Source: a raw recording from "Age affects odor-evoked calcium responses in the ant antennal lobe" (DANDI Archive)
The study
The authors use volumetric two-photon calcium imaging of the antennal lobe in living clonal raider ants (Ooceraea biroi) to ask whether odour coding differs between young, nurse-like ants (about two weeks old) and older, forager-like ants (about two months old). Ants received five general odorants, two alarm pheromones or paraffin oil solvent; odours were at 3% or 48%.

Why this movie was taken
It is one of many recordings, not selected for what it shows. A 61-day-old clonal line B worker was given 48% propionic acid, a general odorant, triggered from 2.4 to 7.4 s. GCaMP6s reports calcium in Orco-positive olfactory sensory axons in the glomeruli. Right antennal lobe; up is lateral, right anterior, though the picture may be rotated or mirrored. Top row: mean of 4 planes 25-70 µm deep; bottom: 4 planes 85-130 µm deep. Left: fluorescence; right: dF/F against the first 3 volumes (dark grey no change, brighter a rise, black a fall). 40 volumes, 1.21 s apart, 0-47.18 s; 0.385 µm per pixel. Other depths are missed. Planes were aligned in x and y only; depth motion can cause flicker or mottling, and bleaching slow dimming.

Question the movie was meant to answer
Does calcium in the glomeruli change around the propionic acid stimulus in this older ant, and if so where, when and for how long?

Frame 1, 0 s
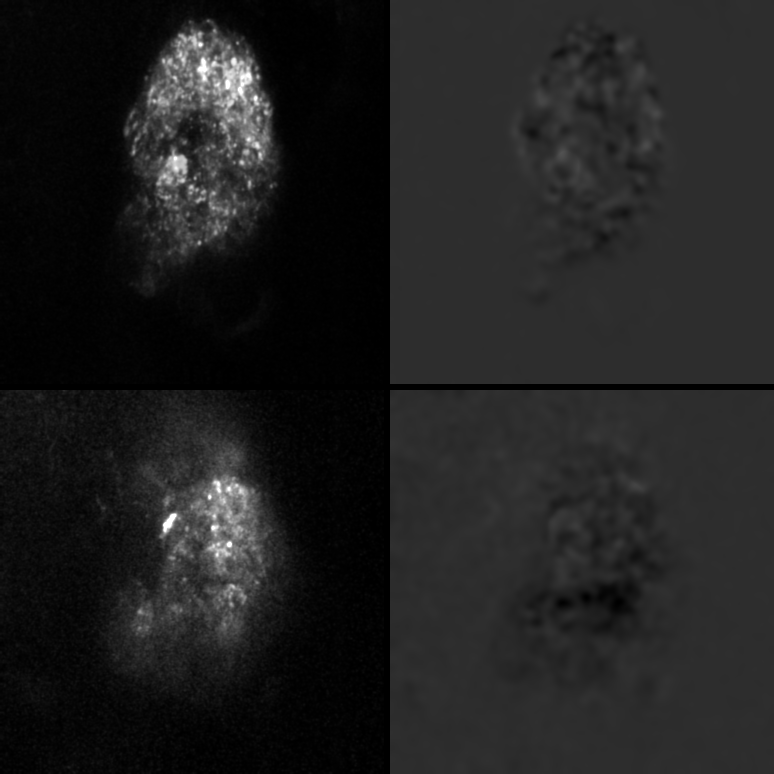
The olfactory sensory neurons that carry the Orco co-receptor send axons from the antenna into the antennal lobe, where their terminals pack into glomeruli and contact projection neurons and local interneurons. In insects generally, neurons expressing the same odorant receptor converge on the same glomerulus, so an odour becomes a spatial pattern of active glomeruli; clonal raider ants have roughly 500 of them. Spikes reaching the terminals open calcium channels, and GCaMP6s brightens, with a decay slow enough to outlast the firing. The experiment asks which terminals propionic acid recruits and for how long. In other insects, acids are often sensed by ionotropic receptors that do not need Orco, so a sparse response here would not mean the ant cannot smell it.

The lobe is now at rest, 2.4 s before the odour trigger. Terminals fill the shallow neuropil with speckled baseline fluorescence, including one compact, bright, glomerulus-like cluster beside a dim core that probably has few labelled axons. Deeper terminals are dimmer and blurrier. No glomerulus stands out as active in dF/F, which shows only mottling and a dark band across the deep lobe's lower part. That band precedes the odour and probably reflects slight tissue movement in depth, rather than inhibition.

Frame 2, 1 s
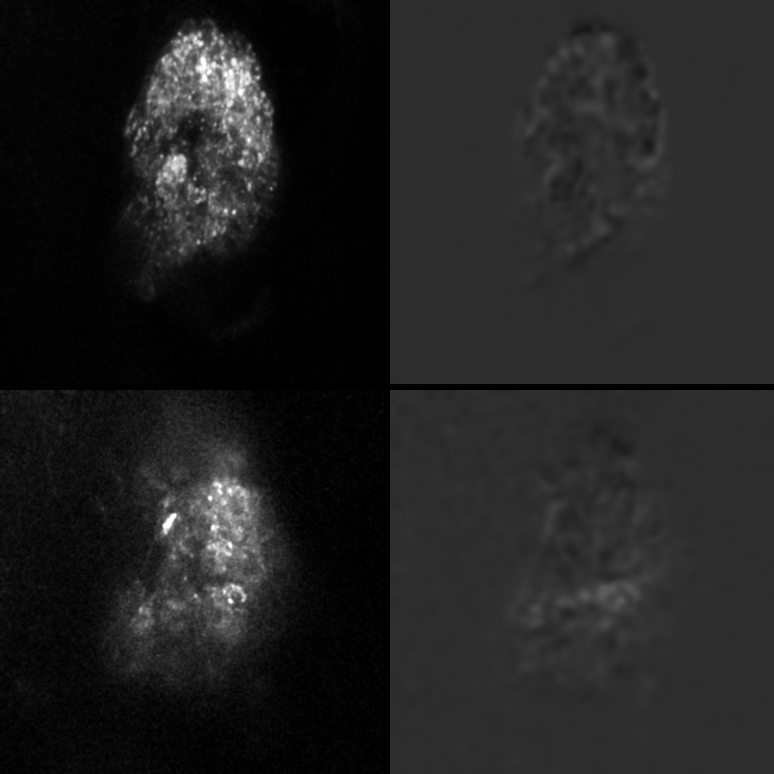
The sensory terminals are still at rest, about 1.2 s before the odour trigger, and no glomerulus shows a convincing calcium response. The deep band that was dark is now slightly brighter than baseline. Because the three baseline volumes include both of these, a dip in one forces a relative rise in the others, so the reversal supports brief tissue movement rather than inhibition followed by excitation. Spontaneous firing could also raise calcium, but it would more likely brighten individual glomeruli than a strip crossing several.

Within that strip, labelled terminals now form a sharper ring around a dim centre, probably one glomerulus in cross-section. In bees and several other Hymenoptera, sensory axons end mainly in the outer rind of the glomerulus, leaving the core to other neurites, which would fit this ring. The shallow terminals keep their resting pattern, with only fine mottling and edge shifts. Flicker of this size sets the level that an odour response must exceed.

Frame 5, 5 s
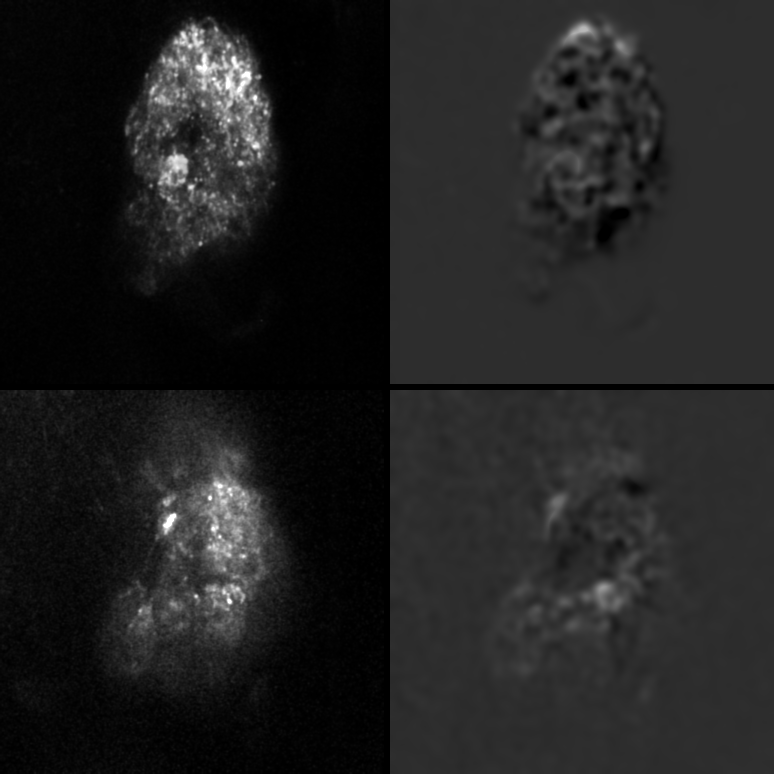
The lobe changes at about the time the odour arrives, and much of the change looks like tissue shifting rather than axons firing. In the first volume after the trigger, the shallow terminals take up a new arrangement, and they keep it at 4.8 s. The probably lateral end brightens by nearly half, a patch near the opposite margin darkens and loses its bright terminals, and the compact cluster looks rounder. The ant may have moved in response to the odour or its airflow, or the timing may be chance; true inhibition could dim terminals, but would not rearrange them.

In the deep lobe, a group of puncta brightens by 35-40% over both volumes. This group lies about 8 µm to one side of the ring-shaped glomerulus, which keeps its outline, so it is probably a neighbouring glomerulus. It is the best candidate for calcium entry, with a weaker spot near the lobe's other margin. However, this strip swung by about 20% at rest and the rise began as the tissue shifted, so a propionic acid response remains unproven.

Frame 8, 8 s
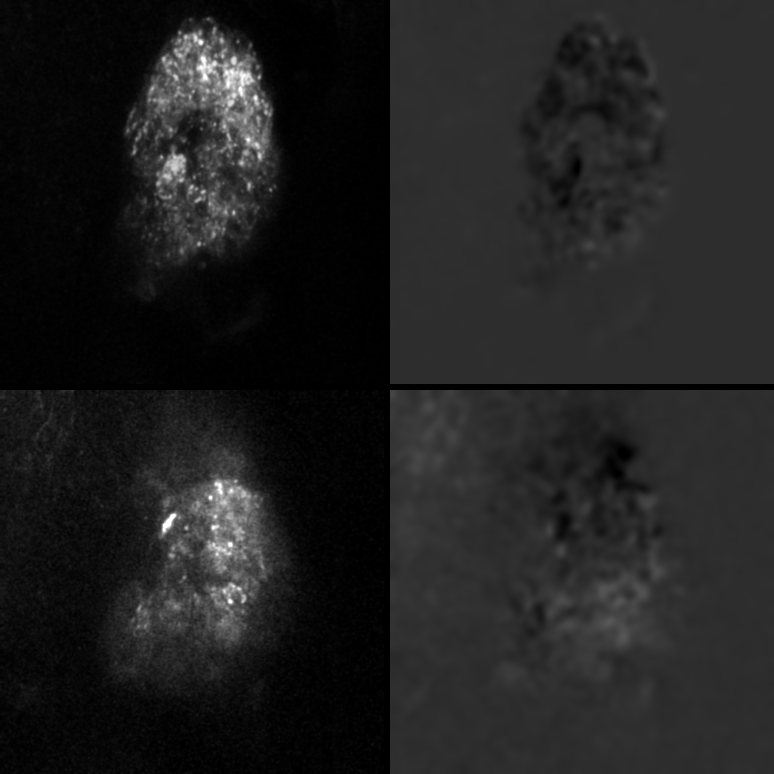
The lobe leaves its odour-period position around odour offset, and no glomerulus holds a clear calcium rise through the stimulus. The shallow terminals keep the arrangement they took up at 3.6 s until 7.3 s, then shift by 8.5 s, so this displacement lasts about as long as the odour. Within it, the deep puncta beside the ring-shaped glomerulus fade from about 40% at 4.8 s to 28% and then 10%. They keep their layout to 6 s, so receptor adaptation or presynaptic inhibition could be shortening a real response; by 7.3 s the layout has changed, so a slipping focal plane remains possible.

By 8.5 s the deep neuropil's probably lateral end dims, the opposite part brightens diffusely, and faint wavy fibres, perhaps tracheae, appear outside the lobe. Sensory axon firing cannot explain those fibres, so the tissue has probably shifted in depth.

The shallow lobe now dims by about 7% overall, and a round area toward the probably lateral end falls from slightly above baseline to 14% below it. Movement or a real fall in calcium after the odour could do this. The patch that lost its terminals regains them.

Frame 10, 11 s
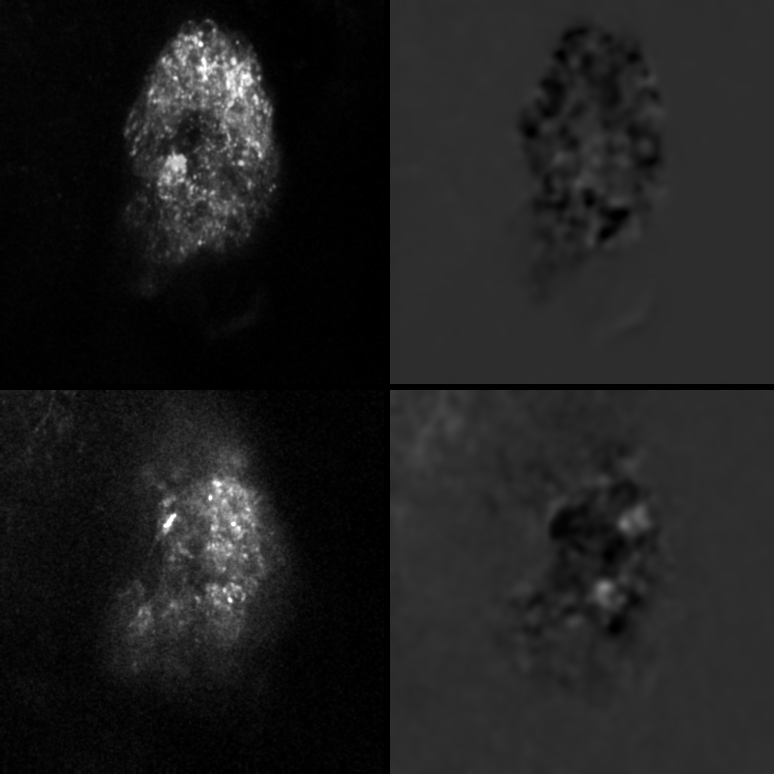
The lobe settles briefly and then shifts again, so two local rises about 3.5 s after the odour trigger ended are not yet a convincing response. At 9.7 s the diffuse deep brightening has gone. By 10.9 s two compact, roughly glomerulus-sized spots brighten in the deep lobe, one by about 27% over the puncta beside the ring-shaped glomerulus and one by about 18% near the probably anterior margin, while terminals between them dim.

Two discrete spots are what calcium entry into selected glomeruli would look like, and sensory axons can fire after odour offset in other insects. However, the anterior spot lies where new bright puncta came into view at 9.7 s, one volume before the area as a whole brightened, which suggests a change of section. The ring keeps its outline beside the other spot. In the shallow lobe, the patch near the opposite margin has again lost its bright terminals, much as at 4.8 s, so the tissue there may have returned toward a similar position. The round dim area seen at 8.5 s stays 15-20% below baseline.

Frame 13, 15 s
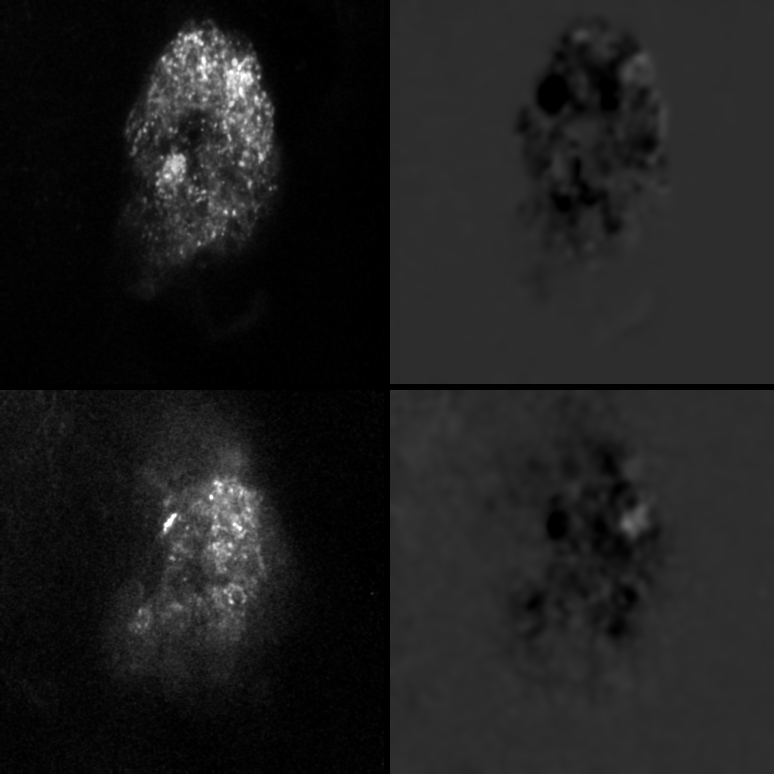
The two deep spots now part ways, but neither shows whether calcium or movement drives it. The spot beside the ring-shaped glomerulus still glows at 12.1 s, about a third above baseline, then drops to 7% at 13.3 s and below baseline at 14.5 s. Its puncta rearrange no more than the surrounding neuropil does, and the shallow terminals barely change between 12.1 and 13.3 s. Calcium clearing from axons that stop firing could therefore explain part of this fade, although the deep lobe dims generally over the same volumes and a small depth shift would do the same.

The spot near the probably anterior margin keeps its place, most of its brightness and its set of puncta throughout. Slow GCaMP6s decay or prolonged firing could sustain it, but so could tissue held away from its baseline section, because those puncta came into view as the area shifted.

In the shallow lobe, the round area that began dimming just after odour offset deepens steadily to about 33% below baseline and spreads to about 15 µm across. Reduced firing could dim these terminals, but the former dark patch weakens and a marginal area brightens as the texture shifts by 14.5 s, which favours depth movement.

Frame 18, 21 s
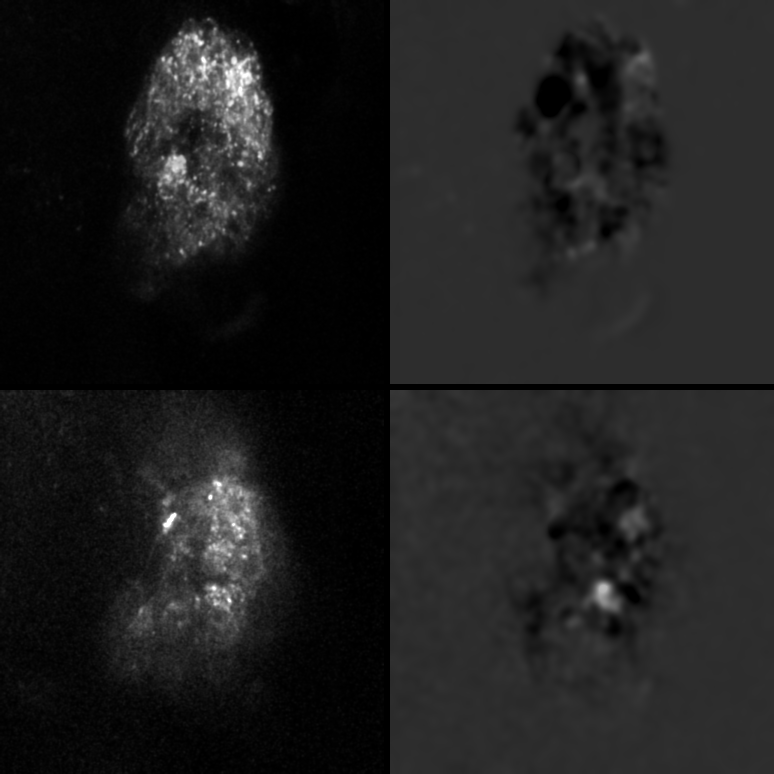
The lobe probably drifts slowly in depth, bringing the glomerulus beside the ring back into a brighter section, rather than answering the odour late. About 8 s after the trigger ended, a faint brightening appears there, spreads briefly as a band by 16.9 s, then condenses into a spot that strengthens to about 55% above baseline at 20.6 s. A new bright punctum enters the group from about 18 s and its layout changes progressively, as a slow shift would produce. The ring itself dims, and a dark patch settles over the half of it farther from the spot. Renewed firing beside it, with inhibition of the ring, remains possible, but one shift moving a neighbouring glomerulus in as the ring moves out is simpler.

The spot near the probably anterior margin has persisted for nearly 10 s, fading only modestly after 14.5 s. A single burst should have decayed further by now, so it needs continuing axon firing or a lasting displacement from the baseline section. The shallow round dark area also persists at about 36% below baseline, which suits such an offset, although reduced resting firing could contribute.

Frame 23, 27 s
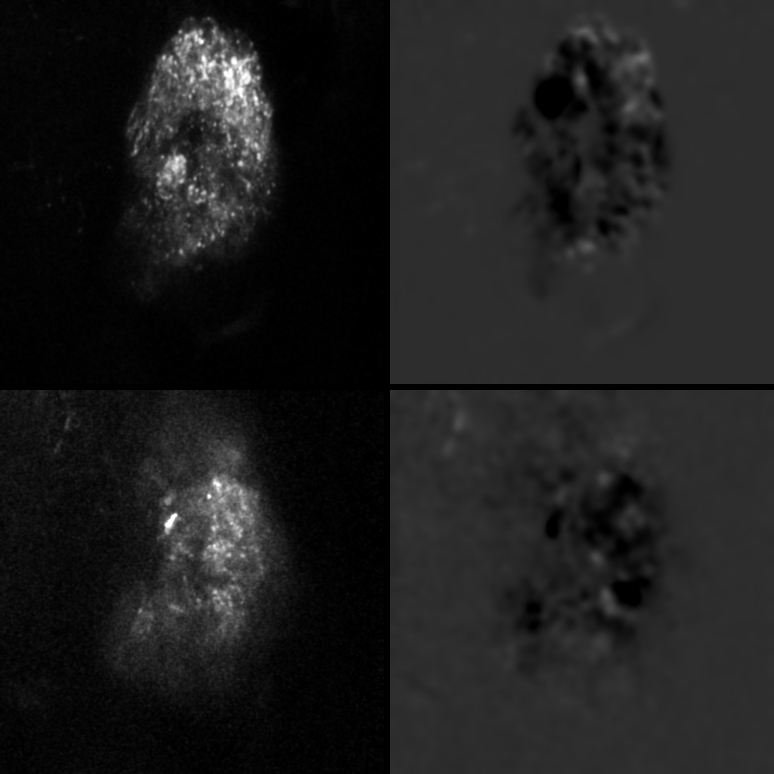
The sensory terminals beside the ring-shaped glomerulus lose their raised signal abruptly, about 19 s after the trigger ended, probably because the tissue slips in depth again. The spot stays about 45-60% above baseline from 20.6 to 25.4 s, then collapses almost to baseline within one volume while the dark patch over the ring widens. Had firing simply stopped, GCaMP6s should usually fade more gradually and leave the terminals' arrangement intact; instead, their compact group of puncta becomes a blurred patch with none of its former layout, although a real fall in calcium could contribute.

Fine fibres, perhaps tracheae, reappear outside the lobe at 23 s while the spot is still bright, and a diffuse haze brightens beyond the probably lateral end at 24.2 s. Neighbouring tissues therefore probably do not move as one rigid block, so the fibres alone cannot date a shift within the neuropil.

The probably anterior spot weakens to baseline, and the shallow round dark area remains, consistent with a lasting offset from the baseline section. No glomerulus shows a convincing late response to propionic acid.

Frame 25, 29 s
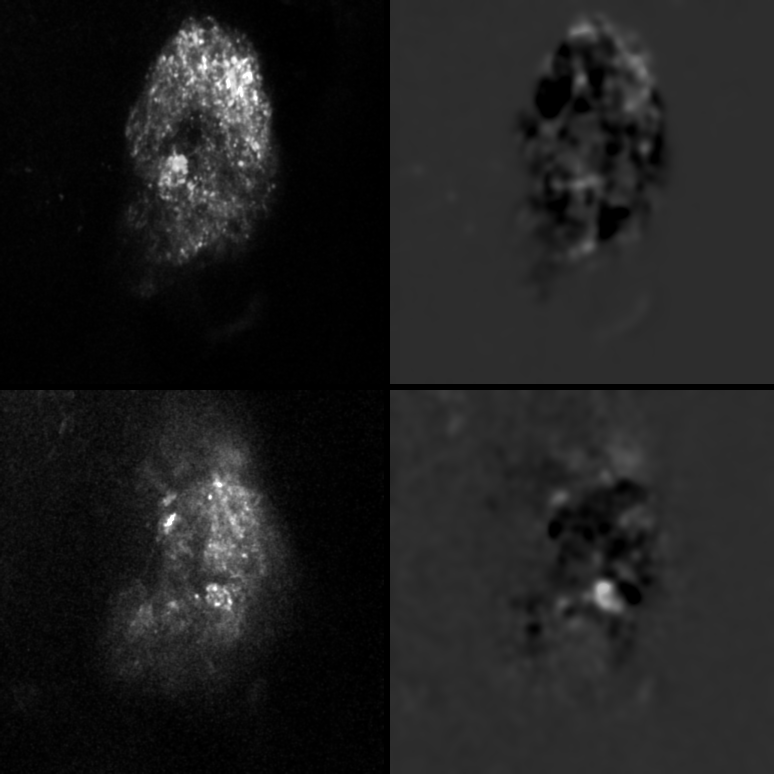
The terminals beside the ring-shaped glomerulus regain their raised signal about 21 s after the trigger ended, most likely because the lobe slips back in depth. The spot returns to about 60% above baseline within one volume at 27.8 s and reaches about 70% at 29 s, as a blurred patch resolves into a compact group of sharp puncta in nearly the layout they had at 25.4 s. A new burst of firing could raise GCaMP6s this fast, but it should brighten the terminals already in view rather than restore a lost arrangement. The ring beside them stays faint under its dark patch.

The shallow lobe shifts at the same time: the bright cluster becomes rounder, and a patch near the margin opposite the probably lateral end darkens progressively, much like the pairing at 4.8 and 10.9 s. In the deep lobe, the haze beyond the probably lateral end brightens again. This repetition without a new odour pulse favours recurring body or brain movement over a late response to propionic acid.

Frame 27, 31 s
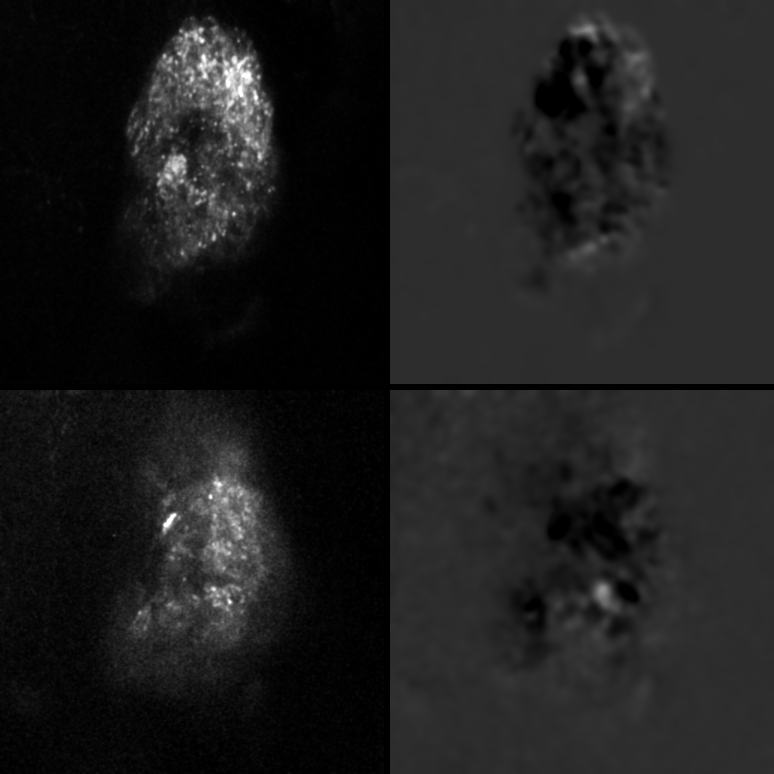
The terminals beside the ring-shaped glomerulus lose part of their raised signal again, about 24 s after the trigger ended, probably as the lobe slips to another depth. The spot weakens from about 70% to 40% and then 30% above baseline, and this gradual fall could match GCaMP6s decay after a burst. However, its compact group of puncta also loosens into a broader, less defined scatter, and the ring becomes clearer beside it, which falling calcium alone would not produce. The dark patch over the ring barely changes as the spot fades, so the two do not always vary together; a small calcium component in the spot cannot be excluded.

In the shallow lobe, terminals near the margin opposite the probably lateral end reappear as bright puncta and their dark patch breaks up, while the rounded cluster lengthens, much as at 8.5 s. Meanwhile, the dark area nearer the probably lateral end enlarges, and dimming deepens in the central deep neuropil. This uneven reshuffling favours tissue deformation over coordinated inhibition, and no late response to propionic acid emerges.

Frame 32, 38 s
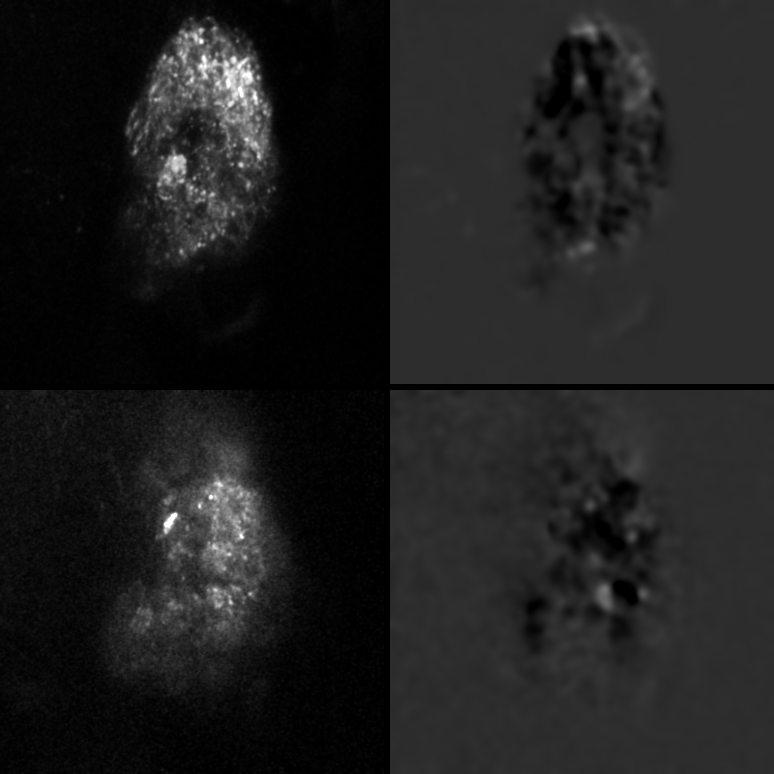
The lobe shifts only mildly roughly 25 to 30 s after the trigger ended, with no sign of a late response to propionic acid. Terminals beside the ring-shaped glomerulus brighten slightly at 32.7 s, then weaken unevenly to about 22% above baseline at 37.5 s, with no further abrupt collapse or return. The dark patch over the ring stays sharp while a small bright point appears on its far side. A bright-dark-bright sequence across one small region is what sideways or depth displacement of dense terminals would leave; inhibition of the ring-shaped glomerulus is possible but would not explain the flanking rises.

In the central deep neuropil, a few fine puncta brighten within the dimmed area from about 36 s. They are much smaller than a glomerulus, so they are probably single axon swellings coming into focus, though local calcium entry could also light them. In the shallow lobe, the large dark area shrinks and partly recovers, and the lobe's overall dimming holds at about 8-10% below baseline. A steady level fits continued displacement better than bleaching, which should keep deepening.

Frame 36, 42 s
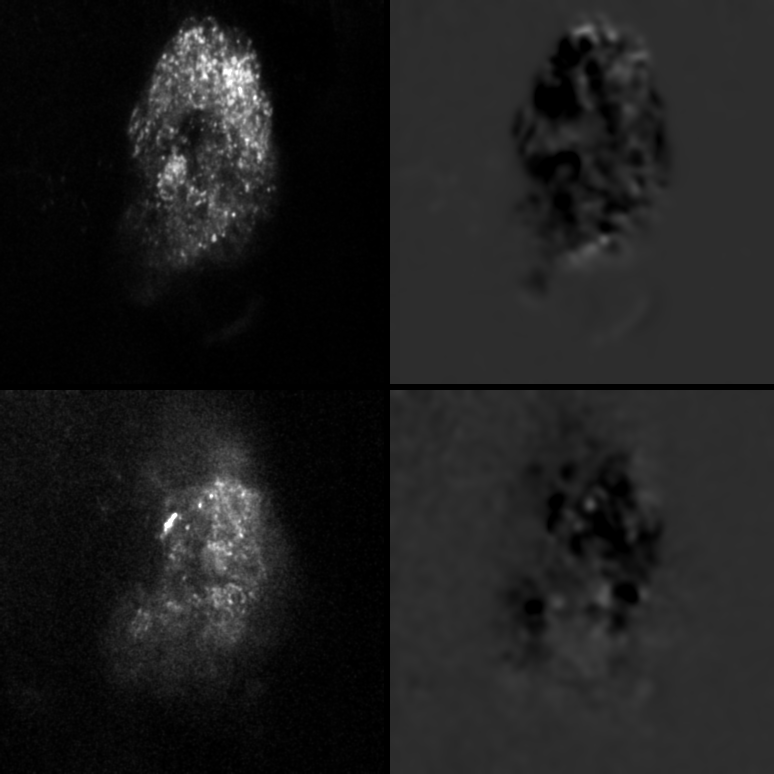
The lobe holds its position for about 4 s and then slips again. Terminals beside the ring-shaped glomerulus brighten to about 40% above baseline at 41.1 s, then lose most of that rise within one volume at 42.3 s, about 35 s after the trigger ended. As this group of puncta dims and loses its layout, the ring next to it is left as the clearer outline around its dim centre. Sensory axons falling silent would dim more gradually under GCaMP6s decay and would keep their layout, so a change of section fits better, although a calcium fall could contribute.

The shallow lobe changes in the same volume: the compact cluster becomes dimmer and grainier, leaving a dark crescent in dF/F, while the dark area nearer the probably lateral end enlarges and sharp puncta appear along the opposite margin. Widespread inhibition could dim terminals at both depths, but would not bring new puncta into view. No late propionic acid response emerges.

